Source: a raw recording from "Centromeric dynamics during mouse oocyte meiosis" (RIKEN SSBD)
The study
The project holds confocal time-lapses on SUMO, PIAS ligases, Sgo2 and PP2A at centromeres, and on centromeric cohesion, in mouse oocytes.

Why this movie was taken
It is one of a set of recordings of oocytes expressing dominant-negative PIAS tethered to kinetochores, either through a Rec8 fragment that is cleavable by its name (this movie) or through a non-cleavable version (nc). The set presumably allows the two to be compared; the record does not state the aim. One live oocyte expresses mNeonGreen-PIAS(dn)-Rec8f-CENP-C. Left: fluorescence, maximum projection of 10 planes 2.6 µm apart; green is the fusion, magenta is H2B-mCherry (chromosomes). Right: transmitted light, middle plane only. 161 frames, about 5.86 min apart, 0 to 937.1 min; 0.119 µm per pixel, 30 µm field. The stage at the first frame is not recorded. Whole-field jumps are probably re-centring on the chromosomes. Images are smoothed, gamma 0.8, with one fixed contrast per channel, so a weak channel may show mostly background; bleaching is uncorrected. Eleven frames are missing and black. The movie was not chosen for its content and may be uneventful.
Question the movie was meant to answer (inferred): where is the fusion seen over time, and how do its signal and the chromosomes behave during the recording?

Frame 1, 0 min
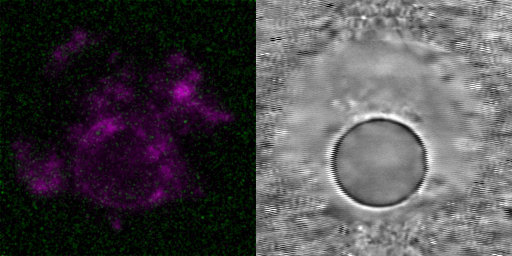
The cell is a mouse oocyte still in prophase I arrest, with its germinal vesicle (the large nucleus) intact. In transmitted light the smooth nucleoplasm stands apart from granular cytoplasm and holds one compact nucleolus about 11 µm across. H2B-mCherry marks decondensed chromatin, with some collected around the nucleolus and other patches spread toward the nuclear periphery. Partial perinucleolar chromatin is typical of a grown oocyte, although a projection cannot show a complete ring.

From other work, falling cAMP lets Cdk1 trigger envelope breakdown; bivalents then condense and align on a spindle. At anaphase I, separase cleaves Rec8 along the arms, while Sgo2–PP2A keeps pericentromeric Rec8 dephosphorylated and protected, so sister chromatids stay together until meiosis II. PIAS ligases promote SUMO attachment to their targets.

The fusion should bring dominant-negative PIAS to kinetochores through CENP-C, probably to disturb SUMOylation there. If its Rec8 linker can be cut, separase could release mNeonGreen-PIAS(dn) from the CENP-C anchor, so centromeric signal might fall around anaphase.

No centromeric foci of the fusion are visible yet. Its weak diffuse signal is roughly half as strong over the nucleus as in the surrounding cytoplasm, so some protein is probably already made but kept mostly outside the germinal vesicle, away from the centromeres. Cytoplasmic autofluorescence could explain part of that difference.

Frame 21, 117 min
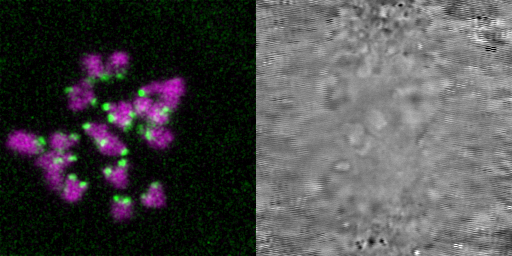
The oocyte has resumed meiosis I: its germinal vesicle has broken down and its chromatin has condensed into separate chromosome bodies, presumably bivalents. The nucleolus was still about 11 µm across at 47 min; by 53 min only a body about 3 µm across remained in the imaged plane as H2B-mCherry-marked chromatin gathered into clumps. The nuclear outline was irregular by 76 min and is now hard to trace. Rising Cdk1 activity probably drives this fast transition.

The fusion now marks centromeres. It shows no foci at 53 min, faint ones at 59 min and clear ones by 70 min, and from about 88 min it holds a steady bright level in sharp dots, often paired, at chromosome edges, as expected for telocentric mouse chromosomes. The CENP-C anchor therefore appears to work. Diffuse signal around the chromosomes hardly changes over this time, so the gain probably reflects fusion reaching the centromeres once the envelope opens, perhaps with stronger centromere binding at M-phase entry (reported for CENP-C in other cells), more than a surge of new translation. Chromatin compaction also concentrates the signal.

The chromosomes remain scattered, with no metaphase plate, consistent with prometaphase I, so linker cleavage is still untested.

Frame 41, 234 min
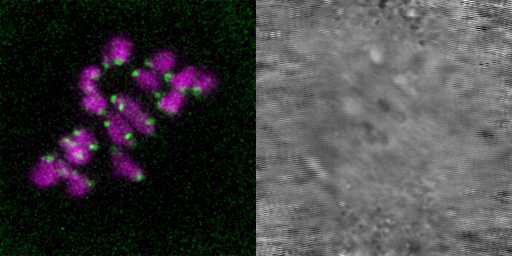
The oocyte is still in prometaphase I, but its chromosomes have begun to organise. H2B-mCherry-marked chromosomes kept rearranging in loose groups until about 193 min, then gathered by 217 min into an oblique band about 24 µm long, still ragged at 234 min. Several central bivalents now lie stretched across this band with fusion-marked centromeres toward opposite ends, as expected if homologous kinetochores are being pulled toward opposite poles. A bipolar spindle is probably forming, although microtubules are unlabelled and rotation of the group could produce some of the apparent gathering in projection. From other work, mouse oocytes build this spindle slowly, from acentriolar microtubule-organising centres.

The fusion stays on centromeres, but many foci look dimmer than at 117 min. Bleaching, focal depth or reduced centromere binding could explain this gradual loss. Separase cleavage is an unlikely cause, because no homologues have visibly separated and there is no anaphase.

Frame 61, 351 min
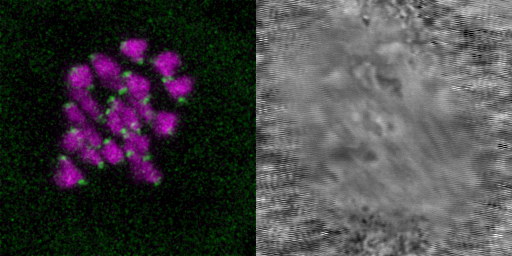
The oocyte is still in meiosis I, and its bivalents have become bi-oriented on what is very probably a bipolar spindle. By 252–275 min many lay side by side, stretched along one shared axis with fusion-marked centromeres at opposite ends. Faint fibrous streaks in a granule-poor zone of cytoplasm run along that axis, supporting the spindle inferred earlier. One bivalent lay well off the group toward one pole; by 293 min no isolated body remained, so it probably congressed.

The plate did not then tighten. From 293 min the bivalents spread into a broader, looser array about 17–20 µm across, where more of them look rounded and separate. The plate may have tilted toward the viewer, or alignment may have loosened; the projection cannot decide.

The fusion persists at centromeres, often at both ends of a bivalent, while diffuse signal rises slightly, perhaps from continuing translation or added background. Homologues have not separated into two sets, so linker cleavage remains untested.

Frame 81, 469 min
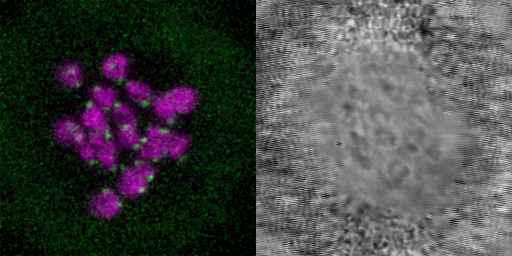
The oocyte remains in meiosis I, with its bivalents bi-oriented but poorly gathered at the spindle equator. From 392 to 428 min many lie parallel and stretched, with fusion-marked centromeres at or near their ends, so opposing kinetochore pull probably persists. They sit two or three deep along that axis rather than in one row. This favours genuinely loose alignment over tilt alone, the question left open at 351 min. By 451–469 min more bivalents look rounded and the fibrous streaks have faded, probably because the spindle tilted toward the viewer; weakening tension is an alternative.

The fusion still marks centromeres, though many foci look fainter by 469 min against slightly raised diffuse signal. Bleaching, depth or slow exchange with a growing soluble pool could contribute. Homologues have not separated into two sets, so this is not evidence of linker cleavage. Loose alignment might reflect disturbed SUMOylation at kinetochores, but one oocyte without a control cannot show that.

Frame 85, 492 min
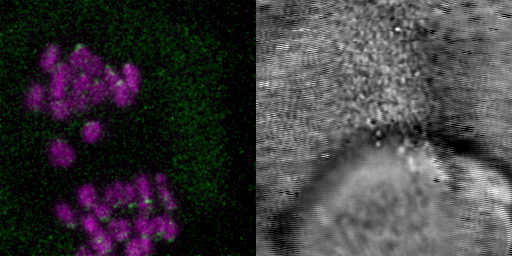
The oocyte has entered anaphase I: its homologues have parted, so separase has very probably become active and cut arm Rec8. At 480 min several bivalents were still strongly stretched between fusion-marked centromeres, which argues against the lost tension considered at 469 min. By 486 min they were elongating and splitting into layers, and at 492 min two chromosome sets lie about 17 µm apart. So fast a parting after hours of loose alignment suggests synchronous cohesin loss.

Two bodies remain between the sets, nearer one of them. They may be lagging chromosomes, or one late-resolving bivalent, and could reflect the poor alignment before anaphase.

The fusion still marks centromeres on both sets at 492 min. Its foci dim modestly by 486 min and change little more as the sets separate, so most of the centromeric fusion has not visibly gone by the time the homologues part. A small early loss to linker cleavage is possible, but motion, stretching and depth could dim foci equally. A curved border now surrounds one set, possibly the cortex or an early polar body; the field jump leaves this uncertain.

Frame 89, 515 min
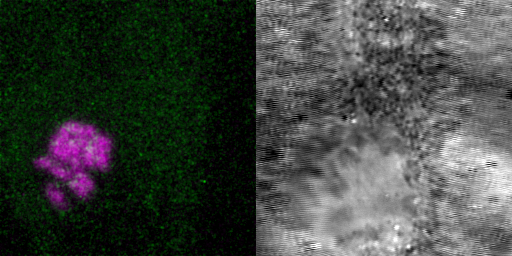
The oocyte is completing anaphase I and probably passing into telophase. The gap between the homologue sets roughly doubled from about 6 to 13 µm by 498 min, suggesting continued poleward movement, perhaps with spindle elongation. The other set then left the field, so its fate and polar body extrusion cannot be followed.

The retained set packed from a loose cluster about 13 µm wide into a main mass about 7–8 µm across. H2B-mCherry brightened as the chromatin crowded together. By 498 min the two lagging bodies had closed on this set, and they still project from its edge, so its kinetochore fibres probably drew them in late. If they were the two halves of one late bivalent, this would be nondisjunction, but chromosomes cannot be counted here.

The fusion's foci weaken mainly now, after the homologues have parted: at 504 min their contrast is about a quarter of the level before anaphase, and it stays below half to 515 min, though weak foci remain throughout. A loss this quick is hard to explain by slow bleaching and fits partial cleavage of the Rec8 linker. The total fusion signal over the retained chromatin falls less, to about the share expected for one of two sets, so crowding, overlap and depth may have blurred foci that were still there.

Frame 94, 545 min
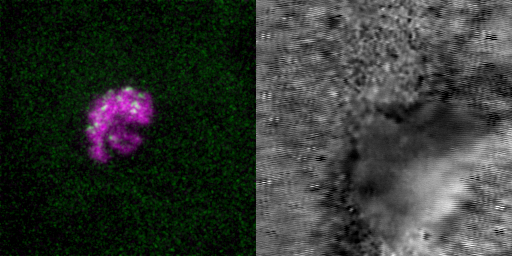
The oocyte is leaving anaphase I, and the fusion's centromeric foci are strengthening again. They are clearer on the retained chromosomes by 521–527 min and become numerous and sharp by 545 min, with contrast close to that before anaphase, although H2B-mCherry brightness does not rise in step. The dip was therefore transient. It fits linker cleavage if separase was then re-inhibited, as is known for mouse oocytes between the divisions (PMC12436617), and intact fusion, newly made or from the soluble pool, reloaded onto CENP-C sites. Alternatively, crowding, depth or tilt hid foci that survived, so the return does not by itself show reloading.

The late bodies have merged with the main mass, which is now a C-shaped cluster about 8 by 9 µm. Most foci lie on its convex side, while its opening faces the side where those bodies trailed. Centromeres thus probably still face the pole, with arms toward the former midzone. A smooth, granule-poor zone beside this set enlarges by 545 min; it may be spindle cytoplasm or a shift in focal plane. No metaphase II plate is visible.

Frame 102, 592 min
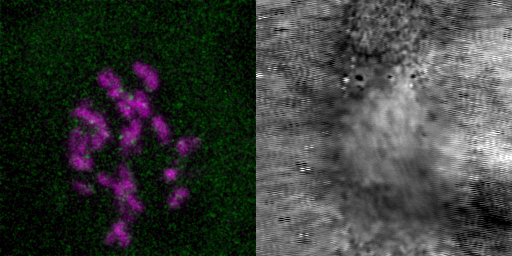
The oocyte has gone directly into a meiosis II-like prometaphase, without re-forming a nucleus that can be seen. Its retained chromosomes stay in the C-shaped cluster through 562 min, then loosen by 574 min. By 586–592 min they have spread into many separate, still condensed bodies over about 15 by 22 µm. So abrupt a spread suggests that microtubules of a reassembling spindle are pulling or pushing them. The enlarged granule-poor zone shows faint fibrous streaks at 592 min, supporting this. There is no plate, and whether the bodies are sister pairs or single chromatids cannot be judged.

One body appears about 8 µm from the cluster at 568 min, on its open side. It may be a stray chromosome coming into the imaged depth, but its origin and later identity are unclear.

The fusion's foci, still sharp at 568 min, become weak by 586–592 min without an ordered parting of chromosomes. Dispersal or depth could explain this, so dimming alone is poor evidence of linker cleavage, further weakening the earlier inference; renewed separase activity cannot be excluded.

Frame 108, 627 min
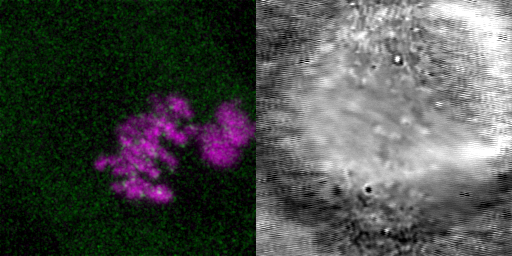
The oocyte is building a meiosis II-like spindle, and its scattered chromosomes are being drawn together on it. Fibrous streaks are clearest in the granule-poor zone at 597–609 min. The chromosomes, still spread over about 17 by 22 µm at 597 min, close to a main group about 13 by 15 µm with a few outliers at 609 min, and to an oblique cluster about 12 by 13 µm by 627 min. Several short bodies now lie side by side across its long axis, as expected if a metaphase II plate is starting, although rotation could exaggerate the gathering.

A second chromatin mass enters beside them from 597 min. By 627 min it is a smooth, rounded body about 7 by 8 µm in which single chromosomes no longer resolve. It is probably the homologue set lost from view after anaphase I, now in the first polar body, but no membrane between the two groups is clear. A thin H2B-mCherry-marked link may be overlap or a trailing chromosome.

The fusion keeps weak foci on the gathering chromosomes but shows none clearly on the rounded mass. Different depth, or poor reloading after cleavage there, could explain this.

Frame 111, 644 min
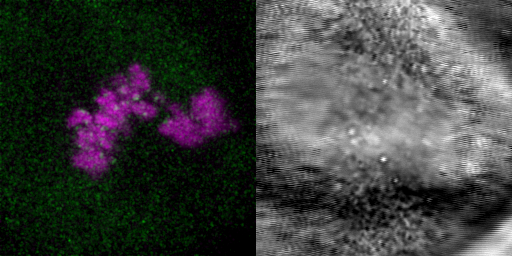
The oocyte is aligning its retained chromosomes into a rough metaphase II-like plate. Between 627 and 644 min they close from a ragged group into an oblique band about 15 µm long and 7 µm deep, apart from a few bodies projecting from its edges. Faint fibrous streaks at 627–638 min run roughly across this band, as expected if kinetochores are being balanced between two spindle poles, although the plate is still uneven and tilt may contribute.

The thin link noted at 627 min now looks more like a small separate chromatin body between the two groups. It is distinct at 633 min, fainter afterwards, and apparently carries a fusion focus at 644 min. It may be a stray chromosome or single chromatid drifting in depth.

The fusion persists as small foci on the aligning chromosomes, with no sustained loss. The presumed polar-body mass becomes indented rather than round, through rearrangement or rotation, and still lacks clear foci apart from possible weak spots at its edge. The retained sister chromatids show no ordered parting.

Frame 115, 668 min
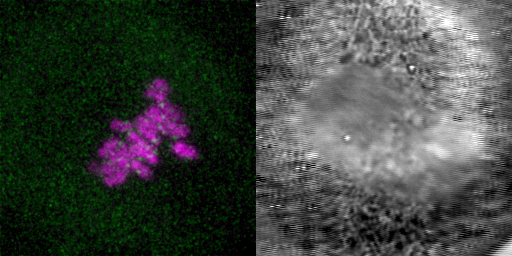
The oocyte holds its retained chromosomes in a rough metaphase II-like plate, but alignment has stalled rather than tightened. The band stays about 13–14 µm long and ragged. From 656 min short bodies lie side by side across it, some with fusion-marked centromeres at their ends. Faint streaks in the smooth zone at 662–668 min run the same way, supporting a spindle axis across the plate. One bright body touching the edge at 662 min stands clear of it by 668 min, probably as an unstably attached chromosome moves toward one pole; a lone chromatid is possible. With only one body parting, this is not anaphase II.

The presumed polar-body mass overlaps the plate in projection at 650–656 min, then fades to a trace by 662 min. It probably left the imaged depth, since it dimmed in place and the plate gained no comparable chromatin.

The fusion's foci keep an essentially constant contrast through this interval while diffuse signal around them rises slightly, so nothing here points to linker cleavage.

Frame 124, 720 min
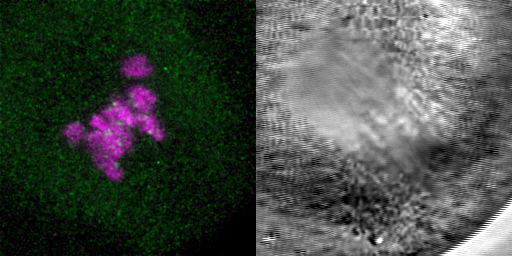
The oocyte is still in a metaphase II-like state, but its plate tightens and then loosens again, so kinetochore attachments probably remain unstable. The chromosome seen apart at 668 min no longer stands alone at 679 min. By 685 min the chromosomes form a compact oblique band about 15 by 5 µm, so the stall noted at 668 min was temporary. From 703 min the band becomes ragged. A rod-like body projects poleward at 715 min, and by 720 min one body is detached beyond the plate's end while another hangs off its opposite side.

Streaked, granule-poor cytoplasm flanks the plate, supporting a persistent bipolar spindle, although tilt could exaggerate the scatter. Failed error correction or weakened sister cohesion could produce it; singly released chromatids cannot be excluded. The sisters do not part into two sets, so this is not anaphase II.

The fusion keeps small foci, several along the plate's edges, while diffuse signal rises by roughly a third by 697 min and then levels off, probably as more fusion is made. Some centromeric fusion thus remains, without a clear sign of cleavage.

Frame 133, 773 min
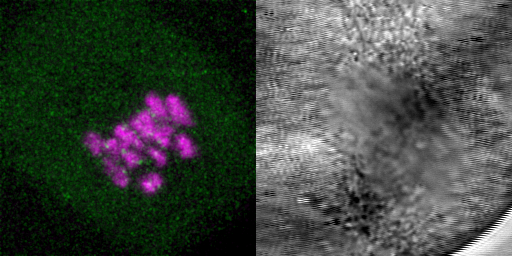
The oocyte is still metaphase II-like, and its plate goes through a second cycle of tightening and loosening. The body detached at 720 min moves in by 726 min and has joined the others by 738 min, in a compact oblique band about 15 by 5 µm. That return fits a sister pair regaining bi-orientation better than a freed chromatid, although merotelic attachment can hold a single chromatid at the plate. Smooth, faintly streaked cytoplasm on both sides of the band supports a bipolar spindle.

The band stays tight until about 750 min. Bodies then project from both faces by 761 min, and at 773 min the chromosomes are spread over about 13 by 10 µm, several standing apart on the side nearer the cell border. Repeated loosening suggests unstable attachments or weakened sister cohesion. The flanking streaks also fade, so tilt may add to the spread. No two sister sets have formed, so anaphase II is not shown.

The fusion keeps small centromeric foci throughout, without sustained loss, so cleavage remains unsupported here.

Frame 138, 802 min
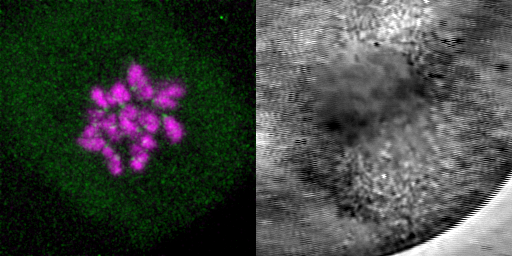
The oocyte remains metaphase II-like, but its spindle has probably turned so that we now look more nearly along its axis. The chromosomes do not scatter further: the oblique group opens gradually, and by 802 min it is a roughly round rosette about 13 µm across. Several outer chromosomes point outward, and some carry fusion foci at their inner ends, as expected for telocentric chromosomes on a plate seen from a pole. The granule-poor zone on the side nearer the cell border also gives way to granular cytoplasm, as if that half of the spindle had left the imaged plane.

Tilt therefore probably explains more of the spread at 773 min than I allowed, though the earlier single-chromosome excursions still suggest unstable attachments. A collapse toward one pole could also turn centromeres inward, and the projection cannot exclude it.

The fusion's small centromeric foci persist and no sister sets part, so neither anaphase II nor linker cleavage is indicated.

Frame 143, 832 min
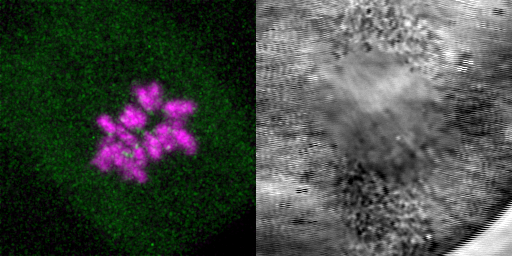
The oocyte remains metaphase II-like, and its spindle has probably turned back partly toward side view without its plate tightening. The chromosomes lose the rosette arrangement by 808 min and by 826 min form a ragged oblique group, with one rod-like body projecting from its end. Meanwhile the granule-poor zone enlarges on the side away from the cell border, and fibrous streaks there become clear at 826–832 min, running roughly across the group. This supports the rotation proposed at 802 min over a lasting collapse to one pole.

At 832 min, however, the chromosomes still spread over about 12 by 11 µm, with several standing apart across a central gap, although the spindle fibres are in view. Tilt alone therefore explains less of the scatter than I suggested at 802 min; unstable attachments or weakened sister cohesion probably contribute. The gap is irregular, so it is not evidence of anaphase II.

The fusion keeps small foci, several near the gap, with no sustained loss that would suggest cleavage.

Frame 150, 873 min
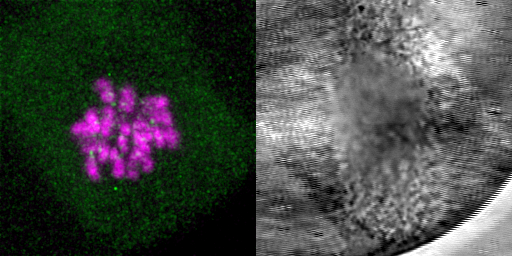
The oocyte remains metaphase II-like, still rearranging its chromosomes without holding a tight plate. The gap noted at 832 min widens by 838 min but closes by 843 min, so it was not sister separation. A thin body then trails from the opposite side at 843–855 min, shortens toward the group at 861 min and is no longer distinct by 873 min. This looks like another excursion and recapture, consistent with unstable attachments, although a lone chromatid or a chromosome changing depth is possible.

From 855 min many short rods resolve, and the group stays about 13 by 12 µm. Several outer rods carry fusion foci at their inner ends, with arms outward; chromosomes led poleward in anaphase II would have their centromeres outermost. The fibrous streaks fade by 867–873 min and smooth cytoplasm now lies over the chromosomes rather than beside them, so the spindle has probably tilted toward end-on view again.

The fusion persists as small centromeric foci, giving no sign of renewed linker cleavage.

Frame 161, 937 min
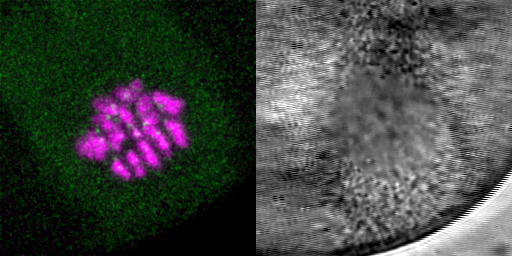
The oocyte ends the recording still metaphase II-like, about 7.5 h after homologue separation, with no second sister segregation. This fits metaphase II arrest, known from other work to depend on Emi2 restraining the APC/C (PMC11811201).

Its chromosomes close into a ragged oblique group about 13–14 by 10 µm at 896–914 min, then open slightly. By 937 min many short rods lie parallel, two or three deep, so they share more order than at 873 min without forming a tight plate. Common spindle forces probably orient them, but smooth cytoplasm still overlies the group without clear streaks, so the spindle axis is uncertain. The rods could be sister pairs or loosened chromatids.

The fusion keeps faint foci, mostly inside the group, and outer arms point outward, unlike centromere-led anaphase II. Those foci have much the same contrast as at 592 min, so some fusion has stayed at centromeres or been replaced there. The only abrupt loss timed to segregation was the transient one just after homologues parted: compatible with linker cleavage, but not proof from this oocyte alone.

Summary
A mouse oocyte must resume meiosis, separate homologues by cutting arm Rec8, then keep sister chromatids joined in metaphase II. This oocyte starts in prophase arrest with its nucleolus intact. Its nucleolus collapses at 47–53 min as the germinal vesicle breaks down, and the fusion clearly marks centromeres by 70 min. The bivalents gather slowly and become bi-oriented by 252–275 min, but remain loosely aligned at 469 min. Homologues part abruptly at 486–492 min, about 7 h after breakdown, with two bodies lagging.

No nucleus visibly re-forms. The retained chromosomes spread at 574–592 min and regather by 627–644 min beside a smooth chromatin mass, probably the polar-body set. They then stay metaphase II-like to 937 min, with repeated tightening and loosening (for example 738–773 min), partly from spindle tilt. The sisters never separate into two sets. Loose alignment suggests unstable attachments or weakened cohesion, but without an oocyte lacking the tether it cannot be attributed to dominant-negative PIAS.

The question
Partly answered. The fusion forms no foci in prophase, when its weak diffuse signal is lower in the nucleus than in the cytoplasm. It loads on centromeres within about 35 min of envelope breakdown, then dims by about half through meiosis I. Non-cleavable recordings dim similarly, so that slow loss is not linker cleavage. Foci are still present on both sets at 492 min, weaken to about a quarter of their contrast by 504 min and return by 521–545 min. They fade again as the chromosomes disperse and then hold a low, steady level from about 580 to 937 min while diffuse signal rises. Homologues separate at 486–492 min, but no anaphase II follows.

The dip after anaphase fits partial cleavage by separase, then reloading. Crowding, depth or tilt could also blur foci. In two non-cleavable recordings foci also dip as homologues part, then rise to about 1.3–1.5 times their earlier contrast; in three cleavable ones, including this oocyte, they recover to about 0.5–1.0 times. That favours some release of the cleavable form, but with so few oocytes, some sets partly out of view and one cleavable oocyte recovering quickly, cleavage is not proven.

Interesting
1. Centromeric fusion recovers within about 40 min of its low point. CENP-C sites may reload from a soluble pool once separase is re-inhibited, so any tethering relief would be brief; but non-cleavable foci strengthen then too, so compaction or general loading may suffice. Confidence: moderate for the return, low for the mechanism. Test: measure focus intensity in 3D in more oocytes of both forms, with a separase sensor, and photobleaching or translation block.

2. The metaphase II-like plate repeatedly loosens, and single bodies leave it (668, 715–720 min) and apparently rejoin. Stray bodies also occur with the non-cleavable fusion, while another cleavable oocyte forms a tight band, so instability does not sort simply by linker. Pericentromeric cohesion may be weak, or error correction persistent. Confidence: moderate for the instability, low for the cause. Test: chromosome spreads to tell sister pairs from single chromatids, Sgo2 and Rec8 staining, labelled microtubules, and controls expressing H2B alone or tethered without PIAS.

3. Anaphase I begins despite loose alignment, and two lagging bodies reach the retained set by 498 min. The oocyte checkpoint is known to tolerate a few misaligned chromosomes (PMC3898714), which would risk nondisjunction. Confidence: moderate for lagging, low for aneuploidy. Test: Mad2 imaging and chromosome counts in the egg and polar body.

